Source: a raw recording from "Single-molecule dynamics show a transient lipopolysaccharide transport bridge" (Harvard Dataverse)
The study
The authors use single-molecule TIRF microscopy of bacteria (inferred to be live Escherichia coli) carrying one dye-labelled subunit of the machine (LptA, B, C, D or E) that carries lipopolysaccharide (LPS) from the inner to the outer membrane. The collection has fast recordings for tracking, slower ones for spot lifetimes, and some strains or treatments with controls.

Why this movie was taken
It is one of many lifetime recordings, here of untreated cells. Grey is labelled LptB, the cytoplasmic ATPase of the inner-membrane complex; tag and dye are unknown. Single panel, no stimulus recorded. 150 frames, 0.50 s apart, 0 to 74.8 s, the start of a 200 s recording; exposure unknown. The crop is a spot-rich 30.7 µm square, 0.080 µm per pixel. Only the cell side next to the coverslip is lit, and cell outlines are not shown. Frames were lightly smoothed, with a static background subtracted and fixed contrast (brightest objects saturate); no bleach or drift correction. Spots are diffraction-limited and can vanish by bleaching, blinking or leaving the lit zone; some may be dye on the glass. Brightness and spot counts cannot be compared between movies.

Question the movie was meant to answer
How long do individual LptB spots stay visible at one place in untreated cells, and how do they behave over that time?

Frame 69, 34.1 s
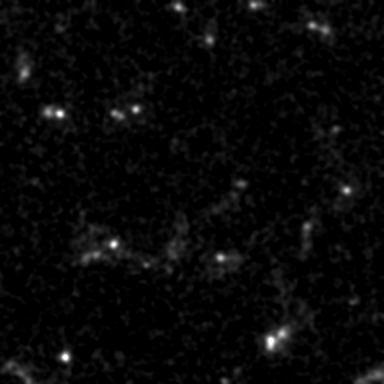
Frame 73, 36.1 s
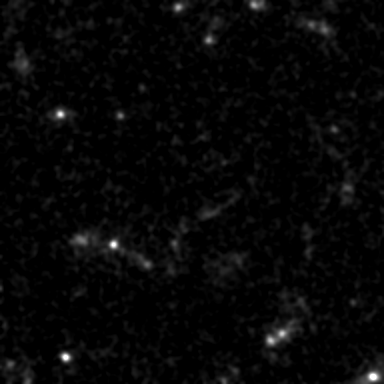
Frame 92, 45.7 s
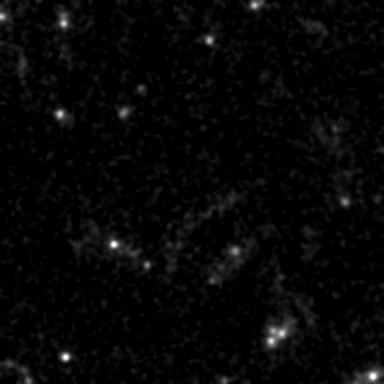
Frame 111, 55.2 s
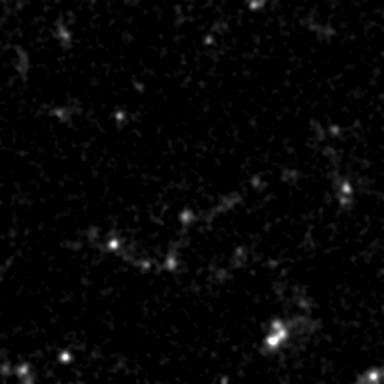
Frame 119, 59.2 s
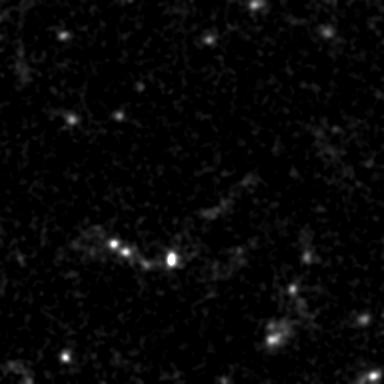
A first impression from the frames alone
A bright cell-edge band gives way to one fixed focus within about 2 s and is not seen again. Seen: from 0 s to about 34 s this corner holds a smooth, bright, curved band, in many frames without an obvious held maximum. By 36.1 s a single compact focus sits there, the band is essentially gone, and the focus keeps its place to 74.8 s, with only a small companion late on. Other haze keeps its spread signal when a focus forms, so this looks like a whole-pool transition. Inference: the band may have been one or very few mobile LptB molecules, unheld for more than 30 s and then captured for at least 39 s. That would give both a long mobile time and a long held time for the same labelled protein. Alternatives are that the band bleached or left the lit zone while another LptB stopped there, or that the band was scattered light, or a background artefact.

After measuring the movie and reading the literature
A new spot joins a persisting LptB haze
In the one event examined, a bright, long-lasting LptB spot appears at a cell edge between two consecutive images, but the faint glow around it does not disappear, so the visible label did not collapse into one spot.

Not testable here: the whole cell (cut by the crop), unlabelled cells, and frames after 150. So that the band is mobile LptB, that the focus is one molecule, and why it stopped are untested.

LptB is the cytoplasmic ATPase that powers LPS export. In slow TIRF imaging a moving LptB smears into haze and a held one forms a spot (established knowledge). The first reader proposed that one band of haze collapsed into one focus at about 36 s. I examined that one event.

The focus is real. It appears between frames 72 and 73 and stays fixed to the end, at least 38.6 s. Drift and splicing are excluded.

The loss of the band at that moment is not real. At higher gain the band is still visible. A focus-plus-band fit keeps a band weight of 0.95 before and 0.90-1.01 over the next 12 s. Total corner light rises by about one spot's worth instead of being redistributed. The after/before haze ratio is 1.21; planted controls with 0, 25, 50, 75 and 100% of the band kept read -0.09, 0.24, 0.56, 0.89 and 1.22 with the same mask.

Some measurements go against a perfectly unchanged band. Longer fit windows give a loss up to 17%, mostly within 12 px of the focus where the clipped core makes the fit uncertain. The band weight later falls to 0.66-0.74 around frames 109-126. Its shape also changes. One of several band molecules may therefore have been captured.

In four LptB movies, 40 of 54 aligned onsets have haze ratios of 0.7-1.3, and 1 of 54 is below 0.3. Medians are 1.03, 1.00, 1.02 and 0.67; the last movie has only 6 onsets and a random-time median of 0.79. The one low case follows an earlier spot and is ambiguous. Persistence is thus common in three of these movies, and less clear in the fourth.

Display processing probably produced the first impression: fixed contrast saturates the focus beside a dim band, and the crop hides the rest of the cell. Background subtraction, smoothing and clipping also limit flux comparisons. The still frames given to the first reader skipped frames 70-72, so a one-frame onset looked like a transition of about 2 s.

The source paper could not be opened. The nearest paper I opened, PMC5078992, describes fast and slow states of PBP1A in the same membrane. Nothing new is left; the correction is that a saturating focus can make persisting haze look lost.

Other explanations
1. Whole-pool capture (band was one mobile LptB). Test: band should vanish; planted 0% reads -0.09, event 1.21. About 0.03.
2. Capture of one of several visible band molecules. Predicts a one-share drawdown; seen 0 to -17%, method-dependent. Compatible with a pool of about six or more, or with a newcomer from beyond the crop. It is a form of the best explanation and is not separated from it.
3. Dye blinking on in an LptB already held. One-frame onset fits equally well; not testable here. About 0.15.
4. Labelled material landing on the glass. Position on the band argues weakly against; not testable here. About 0.1.
5. Band bleached or left the lit zone in a step as an unrelated spot stopped. No step at frame 73; slow fading before and dimming around frames 109-132 are seen. About 0.02 for a step loss.
6. Drift, focus jump or splice. Isolated spot moves about 0.1 px and keeps brightness; frame differences normal. Rejected.
7. Band as scattered light or background. No unlabelled control, so not excluded; it too would make the conversion unreal. About 0.1.

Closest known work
Nearest that I opened: PMC5078992 (passages read): single-molecule TIRF of PBP1A, PBP1B and PBP2 in the E. coli inner membrane; heterogeneous mobility and simulated fast/slow switching matching the data. Same: inner-membrane proteins with mobile and slow molecules. Differs: other proteins, 30 ms frames, no long-held focus in haze.
PMC5147803 (passages read): confined mobility of TonB and FepA in live E. coli, with finite-exposure effects. Same blur problem; different proteins, no onset of held spots in the passages read.
PMC11898776 (passages read): says single-molecule experiments detected Lpt bridge formation, citing the source paper; no LptB trajectories in the passages read.
PMC10842706 (source paper): could not be opened; no comparison possible.
PMC13742822 (opened; no matching text): Lpt structure.
Left as new: nothing established; the claimed transition is not there.

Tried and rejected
Corrected on re-check: the scan in a check (67 onsets) dated foci too early because of its 20-frame median (it put this event at frame 68, ratio 1.03), which diluted its ratios. It is replaced by the aligned scan in a check (54 onsets; this event frame 73, ratio 1.22), with planted and random-time controls. My earlier statement that all four movies had medians near 1 does not survive: other4 is 0.67.
A check: looser scan with wide scatter (event 1.14, planted -0.05); superseded.
A check: fixed-region traces, not relied on because the focus tail enters nearby pixels.
Comparison spots in a check and 'sp2' in a check were misplaced and unused; the isolated spot was re-located at (65,356).
Random times also give ratios below 0.5 in 11 of 179 draws, so a low ratio alone is not proof of conversion.
Extrapolating the frame 37-72 fade would give 39.6 at frames 73-84 and 19.5 at 109-126; the observed far band was brighter, so that line was not a good model and I do not use it.
One candidate elsewhere: other4 (66,182), ratio 0.2. A spot near frame 98 precedes brief haze, a focus forms near 108 and is gone by 135. One molecule or two cannot be told; the pre-event window contains the earlier spot, so it is not counted as a clear conversion.

